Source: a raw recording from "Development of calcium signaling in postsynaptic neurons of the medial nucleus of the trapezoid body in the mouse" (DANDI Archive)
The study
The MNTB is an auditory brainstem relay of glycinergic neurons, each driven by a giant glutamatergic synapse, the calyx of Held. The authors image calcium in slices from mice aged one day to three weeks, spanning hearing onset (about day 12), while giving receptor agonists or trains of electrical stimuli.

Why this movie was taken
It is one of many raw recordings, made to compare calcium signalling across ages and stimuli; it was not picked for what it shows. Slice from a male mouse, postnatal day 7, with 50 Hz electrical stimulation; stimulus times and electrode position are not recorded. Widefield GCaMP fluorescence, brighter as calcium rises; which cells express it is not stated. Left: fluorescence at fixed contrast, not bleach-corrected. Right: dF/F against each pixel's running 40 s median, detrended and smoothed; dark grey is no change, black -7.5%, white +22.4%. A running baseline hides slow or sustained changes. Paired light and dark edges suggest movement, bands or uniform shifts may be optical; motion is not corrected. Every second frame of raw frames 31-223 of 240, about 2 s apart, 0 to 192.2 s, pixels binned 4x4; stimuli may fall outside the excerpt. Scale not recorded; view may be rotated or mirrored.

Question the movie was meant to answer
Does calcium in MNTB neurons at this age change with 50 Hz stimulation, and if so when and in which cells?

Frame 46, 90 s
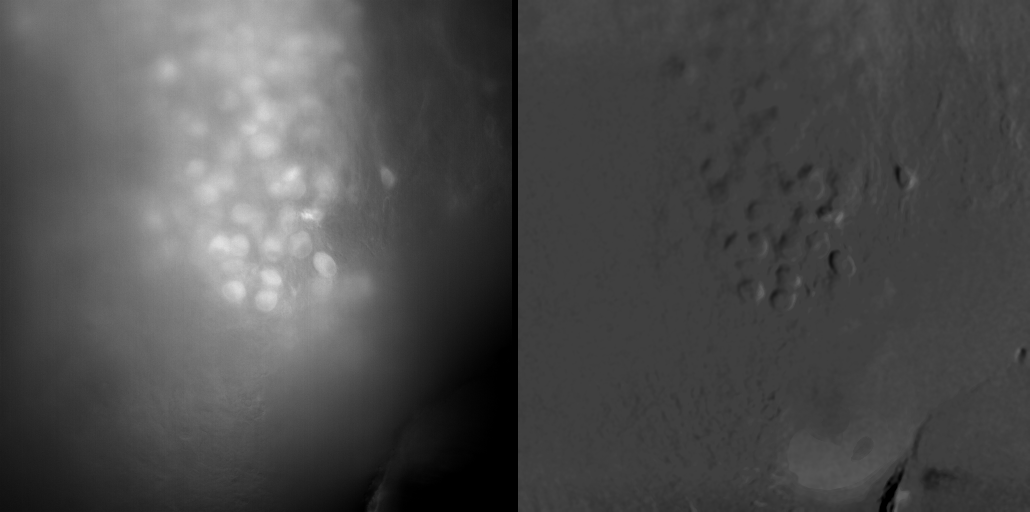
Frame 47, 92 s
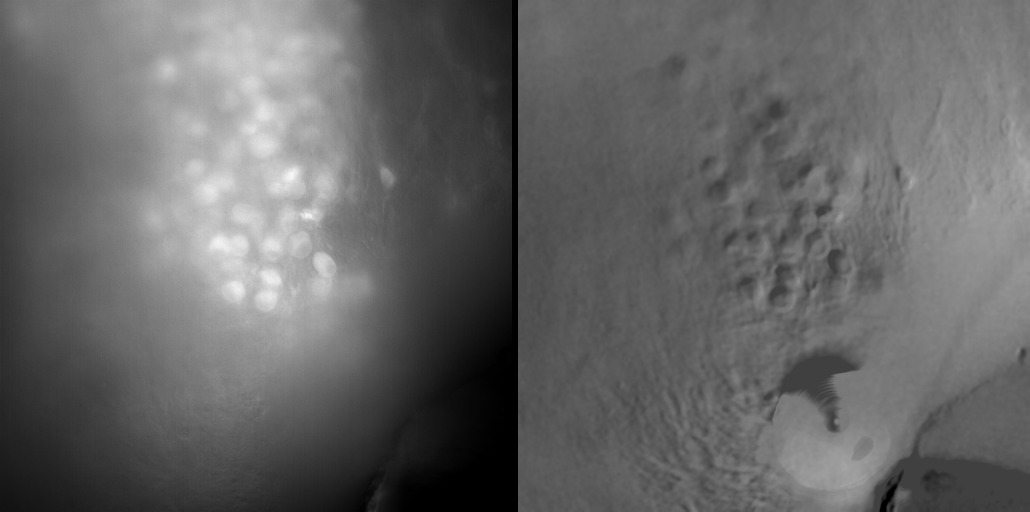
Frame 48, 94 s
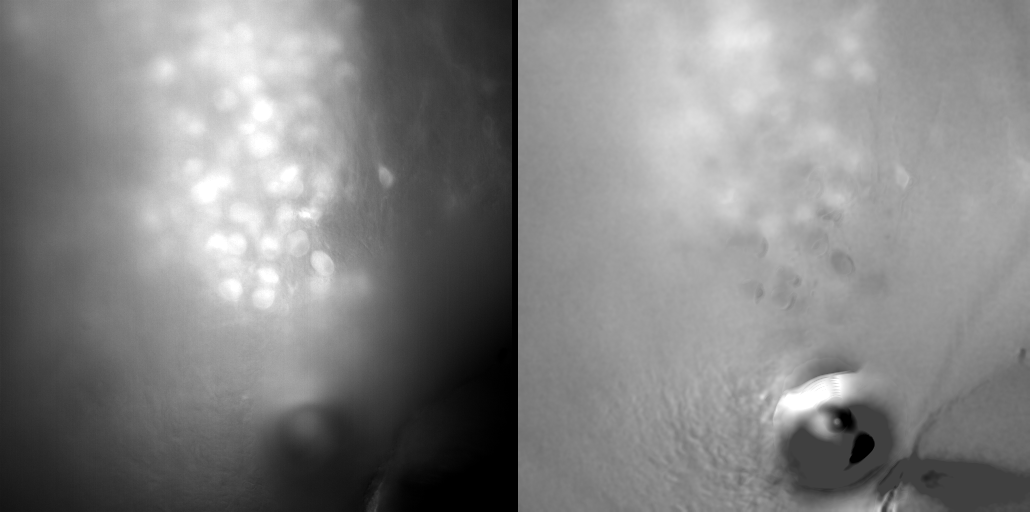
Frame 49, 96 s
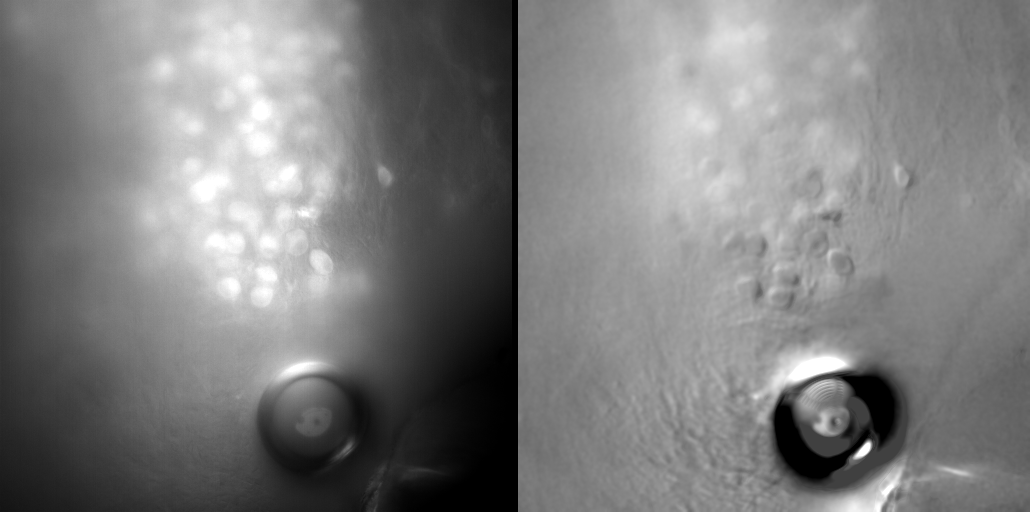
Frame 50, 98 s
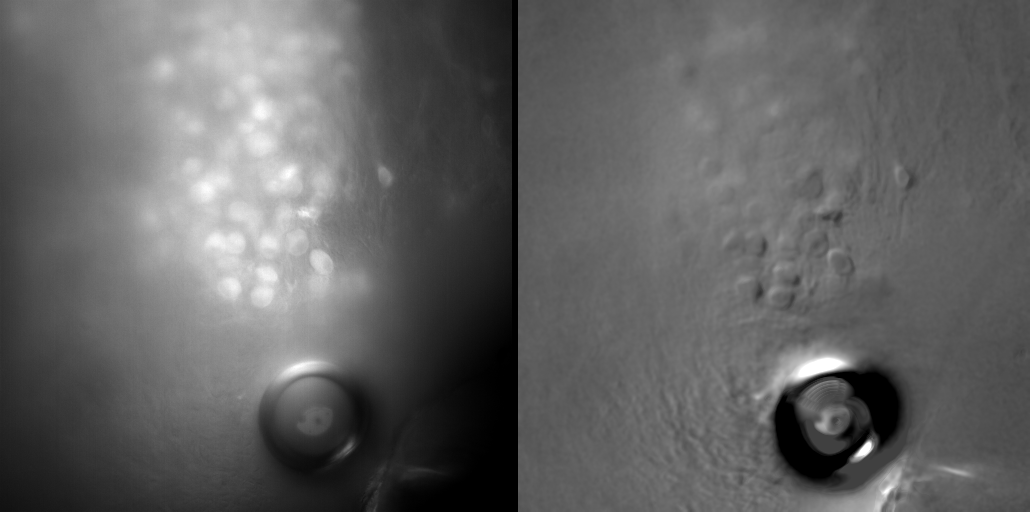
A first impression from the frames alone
Tissue on the fibre side rises and falls before the somata. Seen: at 92 s the cell-poor side is the lightest part of dF/F, while the cluster lags; by 94 s the cluster overtakes it, and at 96 s the fibre side is already falling while the cluster holds. A uniform lamp change would not reverse this spatial ranking. Inference: presynaptic axons may load and clear first, the electrode may lie on that side, or glia or neuropil may contribute. Dim baselines, camera offset and scattered light can distort percentages, so the order of timing is stronger than the amplitudes.

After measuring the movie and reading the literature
Fibre-side tissue brightens and fades before cell bodies
In 3 of 6 recordings from young mouse brainstem slices, tissue to one side of the cell cluster came closer to its full calcium signal in the first responding frame than the cluster did, but which structures carry that early signal is untested.

What cannot be settled comes first: electrode position, stimulus times, skipped frames and synaptic block are all missing, so cause is untested and earlier onset is not shown. Both compartments first rise in the same frame.

What is seen is a robust difference in shape. Within the same camera rows, tissue right of the cluster stands at 82% of its own peak in the first responding frame, against 36% for the cluster; two frames later it is at 75% and the cluster at 97%. In dF/F the fibre side leads, but in absolute light the cluster already gains slightly more. The difference is dozens of times larger than quiet-frame variation. It recurs, less cleanly, in 2 of 5 other movies, making 3 of 6 from two P7 subject ids; three were too weak or disturbed to test.

Could processing make it? Peak-normalised traces with a fixed baseline remove camera offset and the running median. Lamp bands run horizontally, while the effect runs left to right. The equally dim opposite side follows the cluster in this movie. Excerpting matters more: with 100 ms exposures kept every 2 s, a fast and a slow rise from one onset look like an order. A gas bubble and 2-3 px movement arrive from frame 48.

Is it a compartment difference? Responding somata lag their own rings in 11 of 11 cells here and 5 of 5 in the same animal's 100 Hz movie. However, 23 of 34 and 43 of 48 cells did not respond above their rings, none of 41 did in the third movie, and without ring subtraction the lag is small. Far-right strands, which cannot be scattered light alone because their own contrast rises, are fast in 4 of 4 grid patches. Two of three cell-free patches nearer the cells are slow, left-side texture is intermediate, and regional timing changes smoothly with distance. Thin processes filling and clearing faster than somata, blurred by scatter, remains my preferred reading (about 50%), but a recruitment gradient away from the electrode is a serious rival (about 27%) and may coexist.

The first reader's presynaptic idea is weakened by the paper's genetics: GCaMP6f is driven through GlyT2-Cre, so glutamatergic afferents should be dark. Glycinergic processes are an inference.

The paper reports somatic amplitude and area; I found nothing in it on fibre or neuropil timing. The nearest opened result is striatal cholinergic neuropil preceding and outpacing somata (PMC6338468). What remains is a new setting and a caution about the background beneath soma regions. Full-rate frames and a glutamate-receptor block would decide.

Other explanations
1. Spatial recruitment gradient (everything nearer the electrode responds and fatigues first), about 27%. FOR: smooth rightward gradient; slow strands at x370 and fast at x430; lower cluster early at 100 Hz. AGAINST: responding somata lag their own immediate rings, 16 of 16. It can coexist with the best explanation.
2. Trapezoid-body/calyx afferents loading first (the first reader's idea), about 8%. AGAINST: GlyT2-driven indicator should not label glutamatergic afferents; the paper does say Cre activity is unknown.
3. Optics (stray light, bubble, movement, lamp), about 9%. AGAINST: lamp bands are horizontal, the effect runs left-right; frame-47 global shift below 0.7 px; the equally dim opposite side follows the cluster; removing a uniform 85 units leaves about 0.58 v 0.26 of peak (hand calculation). FOR: bubble in frame 48 and 2-3 px shift in 48-50, bubbles in one of the repeats, lamp band in the other; edge test weakened by clipping (46% unclipped).
4. Display or baseline, about 3%: offset cannot change peak-normalised order; fixed baseline reproduces it.
5. Glia, about 3%: no glial indicator expected; rapid rise and fall.

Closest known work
- Nearest, PMC6338468 (opened): GCaMP6s neuropil of striatal cholinergic interneurons precedes somata by about 2 s and decays faster (2.32 v 4.35 s). Same: cell-type-restricted indicator, surround leads and clears first. Differs: that event-triggered lead was in freely moving mice, not electrically driven. Left as new: the same relation during afferent-train stimulation in P7 MNTB slices, with earlier onset not shown.
- PMC13679670 (opened): source; somatic ROIs only.
- PMC11002944 (opened): soma and neuropil GCaMP6s under cortical microstimulation; amplitude and depression.
- PMC4973988 (opened): gerbil MNTB principal-cell collaterals within MNTB; anatomy only.
- PMC12159760 (abstract only): antidromic activation by extracellular stimulation, neocortex. PMC4114201 (abstract only): inhibitory VNTB projections to MNTB.
- Chuhma & Ohmori 2001, Billups 2002: seen only as references; not read and possibly closer.

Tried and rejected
- dF/F ranking as proof: rejected, because absolute gain in frame 47 is larger over the cluster.
- First strand box, which included a soma and the cluster edge, gave soma-like timing; hand-picked patches then looked 2 of 3 fast; an unbiased grid narrowed the claim to the far right.
- Soma in the fibre zone as a same-place control: withdrawn, since nearby strands at x370 can be equally slow.
- Pooled soma-minus-ring median over 34 cells is near zero; 23 of 34 and 43 of 48 somata do not exceed their rings and say nothing on lag; 4 main-movie cells fall relative to their ring (movement likely).
- Whole-soma traces without ring subtraction lag little (0.28-0.53 v 0.32-0.61; 0.74-1.00 v 0.77-1.00), and one in each direction is a tie, so the lag depends on subtraction.
- 100 Hz outer-row timing: rejected, lamp band in frame 48.
- Onset order: not resolvable at 2 s.

